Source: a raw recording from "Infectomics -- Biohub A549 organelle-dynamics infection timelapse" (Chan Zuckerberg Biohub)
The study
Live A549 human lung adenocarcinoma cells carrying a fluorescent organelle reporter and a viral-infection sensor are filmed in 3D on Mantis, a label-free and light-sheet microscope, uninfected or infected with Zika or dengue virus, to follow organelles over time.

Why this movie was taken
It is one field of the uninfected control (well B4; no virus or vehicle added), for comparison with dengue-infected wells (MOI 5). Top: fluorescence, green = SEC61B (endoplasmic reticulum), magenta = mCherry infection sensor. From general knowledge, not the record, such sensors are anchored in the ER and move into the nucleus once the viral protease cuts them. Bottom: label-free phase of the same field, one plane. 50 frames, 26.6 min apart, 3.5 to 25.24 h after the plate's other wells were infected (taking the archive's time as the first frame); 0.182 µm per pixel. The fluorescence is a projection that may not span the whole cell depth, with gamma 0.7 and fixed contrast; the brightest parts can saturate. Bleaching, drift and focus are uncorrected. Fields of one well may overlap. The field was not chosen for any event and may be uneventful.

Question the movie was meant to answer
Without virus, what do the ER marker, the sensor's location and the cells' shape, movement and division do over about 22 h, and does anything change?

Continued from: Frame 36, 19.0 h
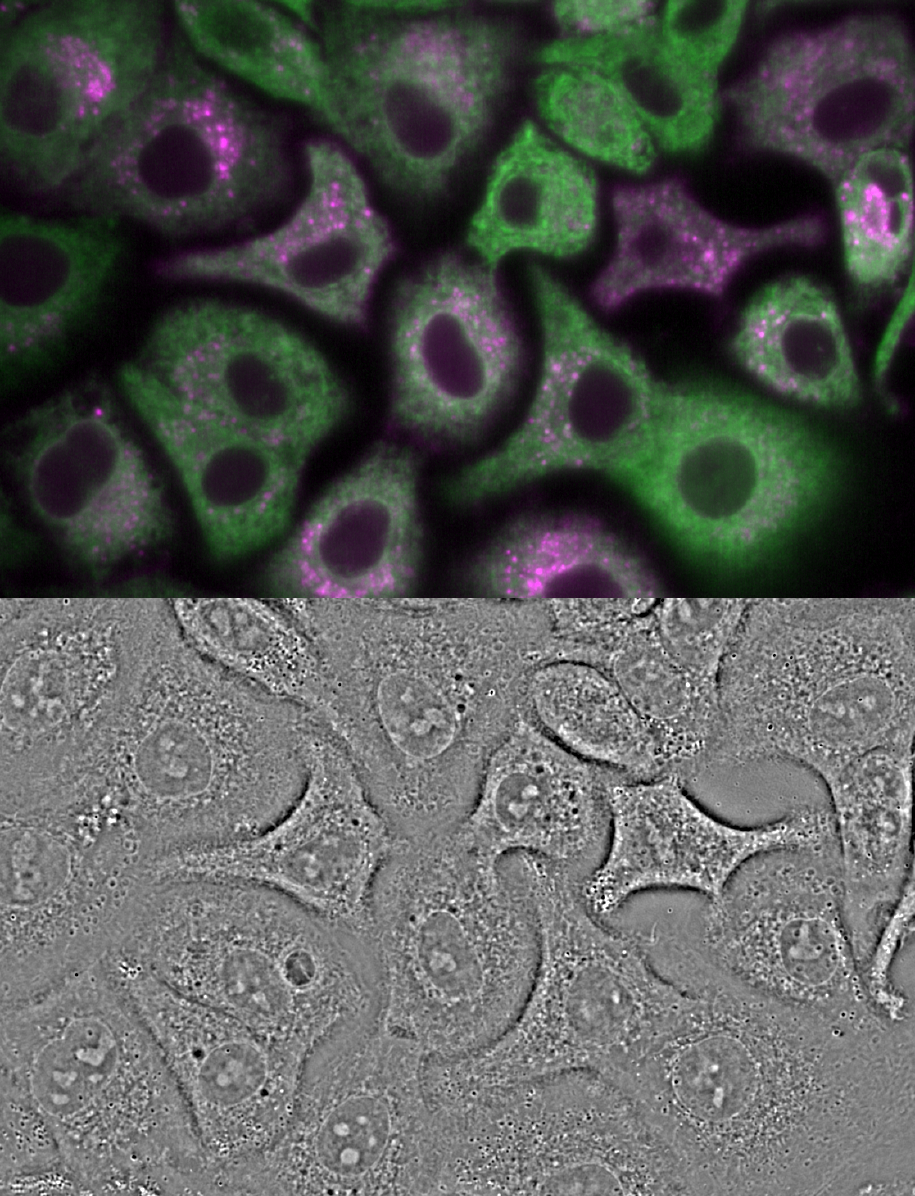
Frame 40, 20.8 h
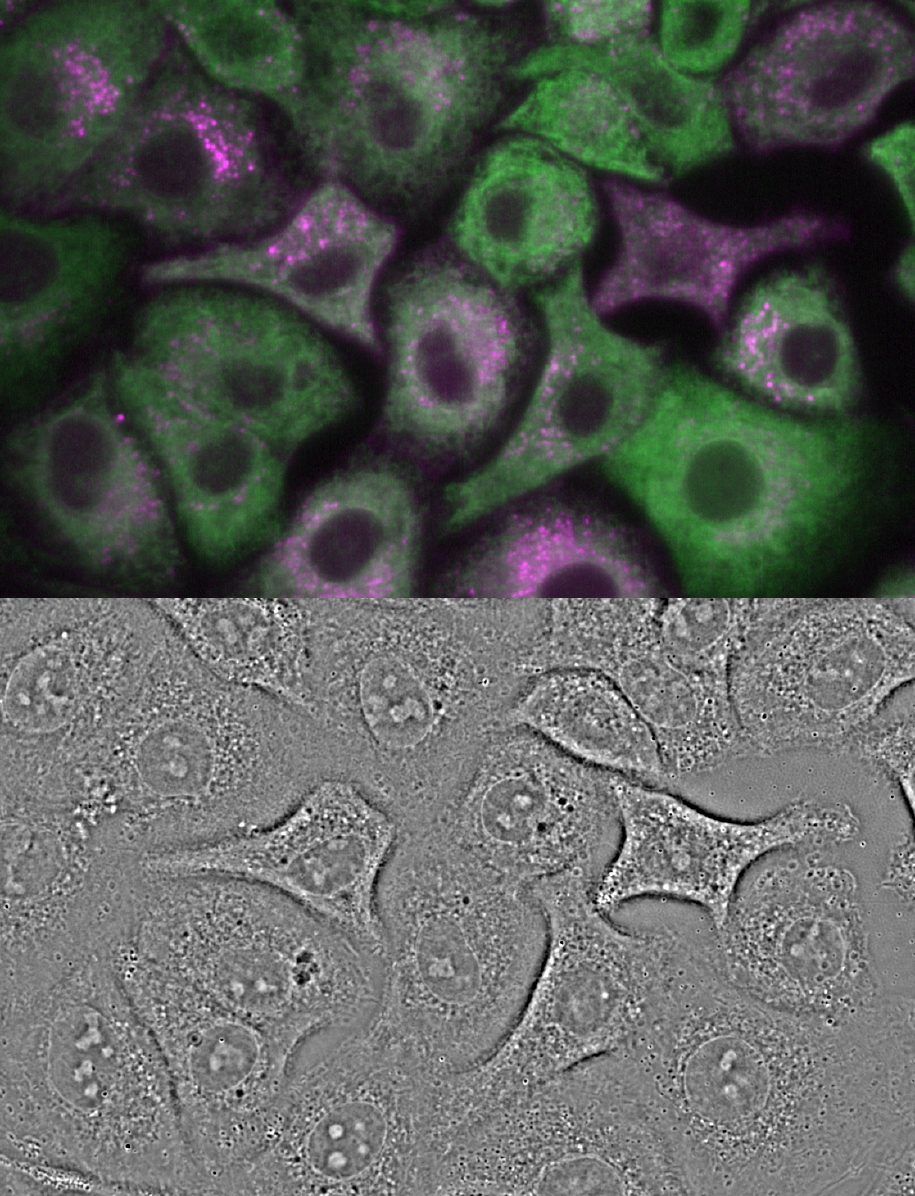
The uninfected cells keep trading contraction for spreading. The compact SEC61B-rich cell withdraws its pointed corner and flattens into a broad disc, mostly by 19.9 h, closing the notch against the cell below. Its ER now shows swirling strands around the nucleus, probably because thinning spreads the network out. The small respread cell leaves the field by 20.4 h. A nucleus seems visible at 19.9 h, but no sister was seen, so its mitosis stays probable rather than proven. As it leaves, a sensor-poor cell edges in, and the gap stays open.

In the upper cell of the lower-left pair, the round SEC61B-free body looks like a cluster of dark granules at 20.8 h. Its phase contrast has changed repeatedly with focus, so one granular frame does not show that it is breaking down. The cleft nucleus at far lower left smooths into one oval by 20.4 h, supporting a reversible fold.

The triangular cell keeps its tail, while puncta gather in its upper arm. Nuclear contrast fluctuates with focus, without sustained sensor accumulation.

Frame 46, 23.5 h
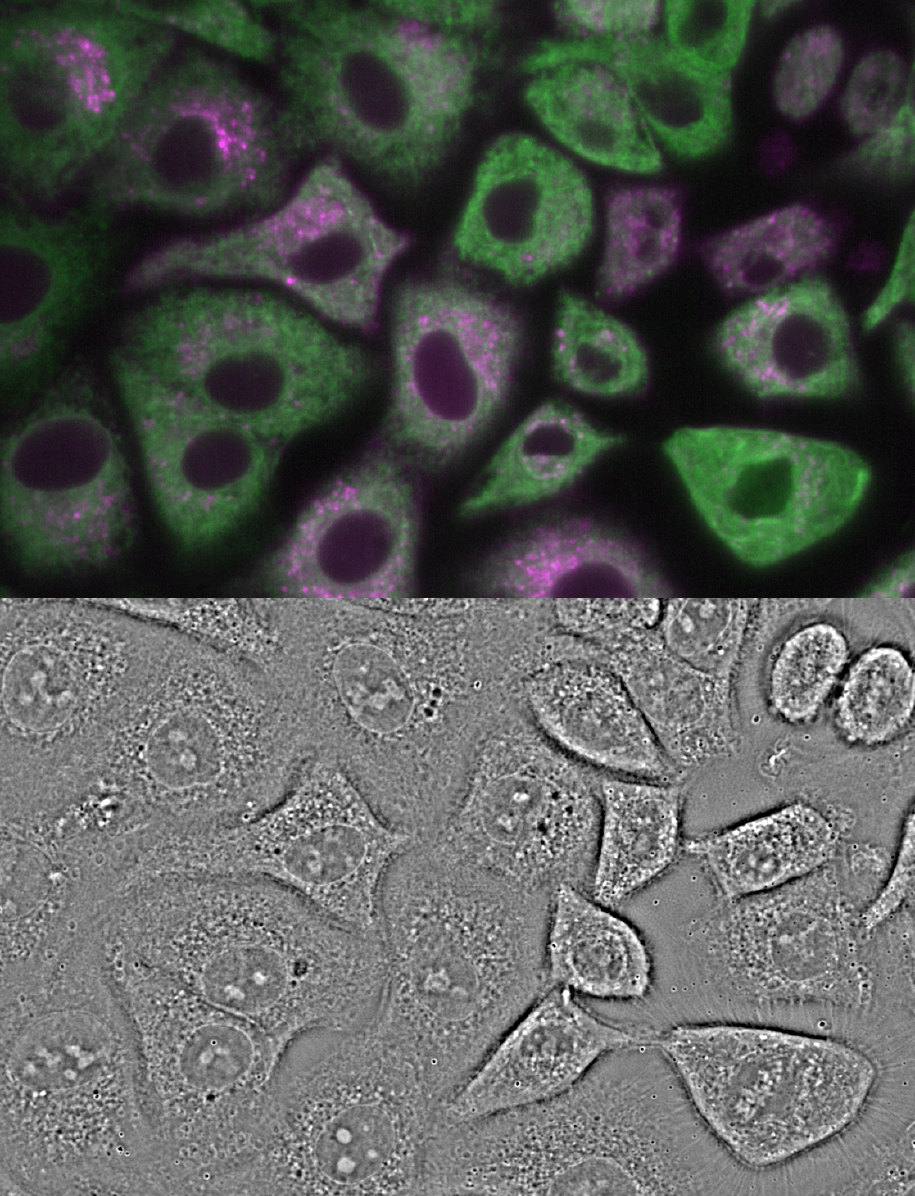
Three uninfected cells complete division within about two hours and a fourth is in mitosis, showing that this control is still cycling late in the film. The four-cornered cell draws in its arms by 21.7 h and is two rounded daughters by 22.1 h. The triangular cell below it is a sphere about 25 µm across at 22.1 h, with a central region lacking SEC61B, probably where the spindle and aligned chromosomes exclude ER, as in other human cells (PMC9066052). By 22.6 h it is two daughters. The elongated, sensor-bearing cell at the upper right rounds at 23.0 h and has divided by 23.5 h. The first two pairs are already respreading, and thin links between sisters are probably midbody bridges or residual contacts.

Sensor puncta pass to both daughters, and re-forming nuclei show no sustained sensor gain. The large SEC61B-rich cell loses its nucleoli in phase by 23.0 h. By 23.5 h it has contracted, leaving retraction fibres, and a granular bar crosses its angular ER-poor centre. This is most likely a metaphase plate in a cell that has not fully rounded, though chromosomes are unlabelled. These rapid roundings make mitosis likelier for the cell that rounded at 18.1 h, but don't prove it. The clustered timing may be chance.

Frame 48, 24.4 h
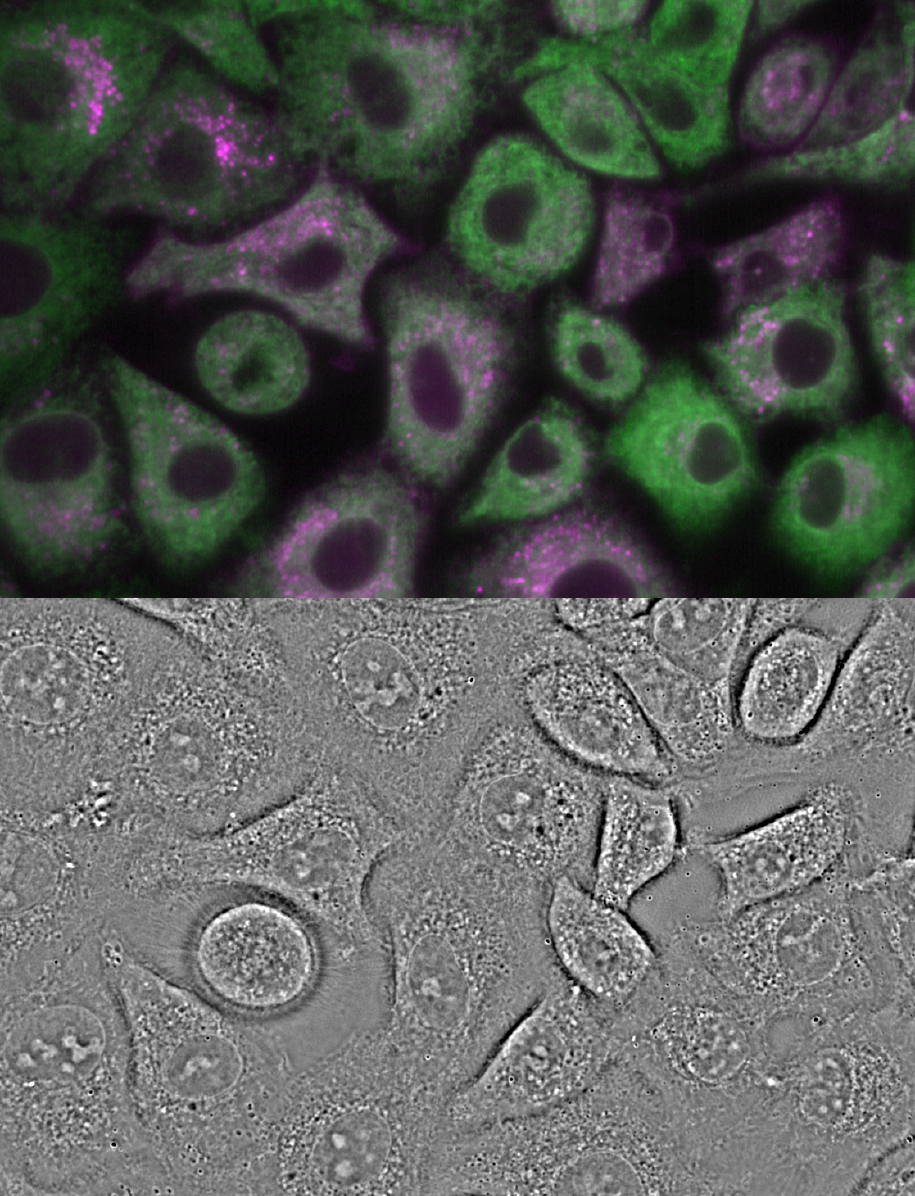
Division continues in this uninfected field, as the large SEC61B-rich cell completes its mitosis. It becomes two daughters by 23.9 h, after being caught angular rather than spherical at 23.5 h; full rounding between frames cannot be excluded. Their new nuclei face each other, with a sensor-bearing patch on the far side of each, probably where vesicles cluster near the former spindle pole. A thin SEC61B-containing thread still links them faintly at 24.4 h, probably an ER-containing midbody bridge.

The upper cell of the lower-left pair then enters mitosis. At 23.9 h it is still spread, but its nucleoli have faded and SEC61B signal invades the nuclear area, suggesting envelope breakdown. By 24.4 h it is a sphere ringed by retraction fibres, its small ER-poor centre probably holding the chromosomes. Its neighbour stays flat and in interphase.

The upper-right sisters flatten and elongate, and earlier daughters keep rebuilding rounded nuclei. Sensor remains mainly cytoplasmic through these envelope cycles, with no sign of cleavage.

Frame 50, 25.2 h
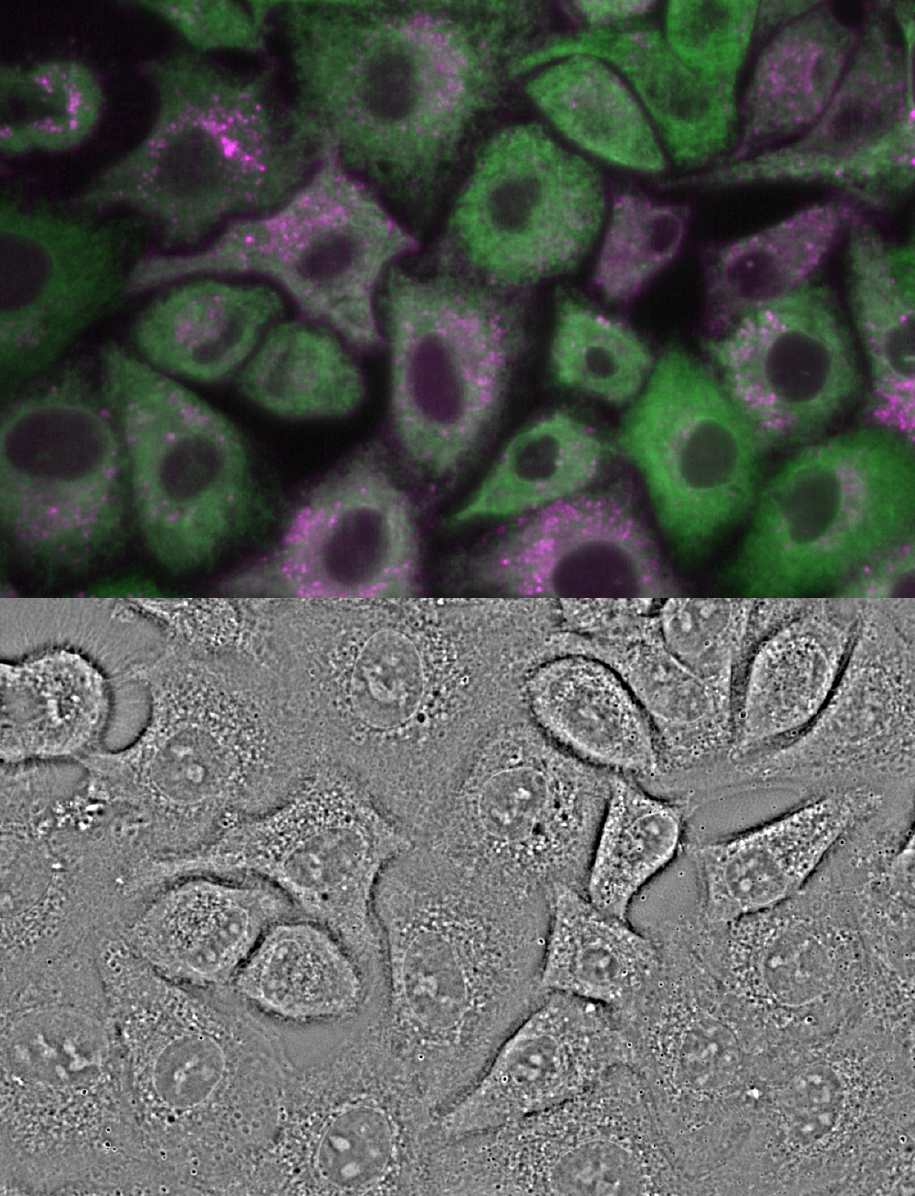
Cell division is still under way as the film ends. The sphere at lower left becomes two touching daughters by 24.8 h, confirming its mitosis; it goes from spread to divided in under an hour. By 25.2 h both daughters are flattening, and one shows nucleoli in phase, so its nucleus is rebuilding. Their flat neighbour widens beside them.

The puncta-rich cell at the upper left is still spread at 24.8 h, with SEC61B outlining its nucleus, but the nucleoli and nuclear rim seen earlier in phase have faded, as in cells here about to divide. At 25.2 h it is rounded and trailing retraction fibres, its puncta collared around an ER-poor core. This is very probably mitosis; its waisted outline suggests cytokinesis, but the field edge hides too much to fix the stage.

The SEC61B-rich sisters spread and close the gap between them, with a refractile dot there that may be a midbody remnant. One sensor-rich daughter at the right-hand gap keeps a tiny spot within its nuclear outline, probably a membrane fold or overlying vesicle. Protease release should fill the nucleus diffusely, which is not seen here.

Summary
These uninfected A549 cells balance actomyosin contraction against substrate adhesion, carry their ER along as shape changes, and periodically round up to divide. At 3.5 h they are spread and in interphase, with SEC61B in a perinuclear-dense network and the sensor in cytoplasm and mobile puncta, probably lysosomes. One cell breaks down its nuclear envelope at about 7.5 h and is two daughters by 7.9 h. From about 9 to 21 h, cells contract, respread and sometimes migrate one by one. The triangular and four-cornered cells hold drawn-in shapes for many hours, while the compact SEC61B-rich cell flattens by 19.9 h and its ER strands become visible. A cell that withdraws from the gap and becomes a daughter-sized round body at 18.1 h has probably divided, though no sister is in view.

Division then becomes frequent: the four-cornered cell by 22.1 h, the triangular cell by 22.6 h, the elongated upper-right cell by 23.5 h, the large SEC61B-rich cell by 23.9 h and a lower-left cell by 24.8 h. Another cell has very probably entered mitosis at 25.2 h. Daughters respread, rebuild their nuclei and inherit sensor puncta.

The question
Without virus, the ER stays a continuous-looking network that thins, thickens and divides with the cell. The sensor stays mainly cytoplasmic: median nuclear signal is about 0.4-0.5 of the surrounding cytoplasm throughout, with no sustained build-up even after envelope breakdown. Cells reshape locally, move modestly and divide at least six times, mostly after 21.7 h. The marker itself changes: by about 22.6 h SEC61B signal has fallen by roughly 30-60% in cells that stay put, fastest in the first hours, while sensor signal is roughly stable or rises. SEC61B also fades in control cells lacking the sensor and in a dengue-infected field, so neither sensor nor virus causes it. Bleaching is likely, but falling expression is not excluded.

The movie answers this clearly for gross behaviour and sensor location (3.5, 9.7, 20.8 and 25.2 h; divisions at 7.9 and 22.1 to 24.8 h) but only partly for marker levels, which projection, focus, saturation and bleaching limit. The quiet nuclei are meaningful because the sensor does respond: in one dengue-infected field of this dataset the same nuclear ratio starts at about 0.5, reaches about 2 by 9.7 h and nearly 3 by 12.8 h.

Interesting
Five confirmed divisions fall within about three hours. Another field of this well also divides mainly late, from about 16 h, but a third shows one clear division, near 11 h, and a control field in another well divides throughout. Chance or local partial synchrony therefore fits better than a plate-wide trigger. I am sure of the cluster but not of its cause. Counting mitoses across all control fields, with a FUCCI cell-cycle reporter, would test it.

The four-cornered and triangular cells spend roughly ten hours drawn in on anchored arms before dividing, and their daughters lie roughly along the former long axis. Other cultured cells also align spindles with their interphase axis, through adhesion cues (PMC4910015) or chromatin signals to the cortex that need no fixed adhesive cue (PMC7521479). Confidence is low with two examples, and daughters may shift as they respread. Micropatterned adhesion with labelled spindles and retraction fibres would test it.

Sensor puncta persist and reach both daughters without virus. They probably show ER protein turnover that leaves mCherry, which resists lysosomal acid and proteases (PMC10085801), in lysosomes. Their location is clear, their identity only moderately likely. LysoTracker or LAMP1 co-imaging, and blocking ER-phagy or lysosomal proteases, would separate lysosomes from aggregates. The dengue field starts with similar puncta, so infection should be scored from diffuse nuclear signal, not total or punctate sensor.

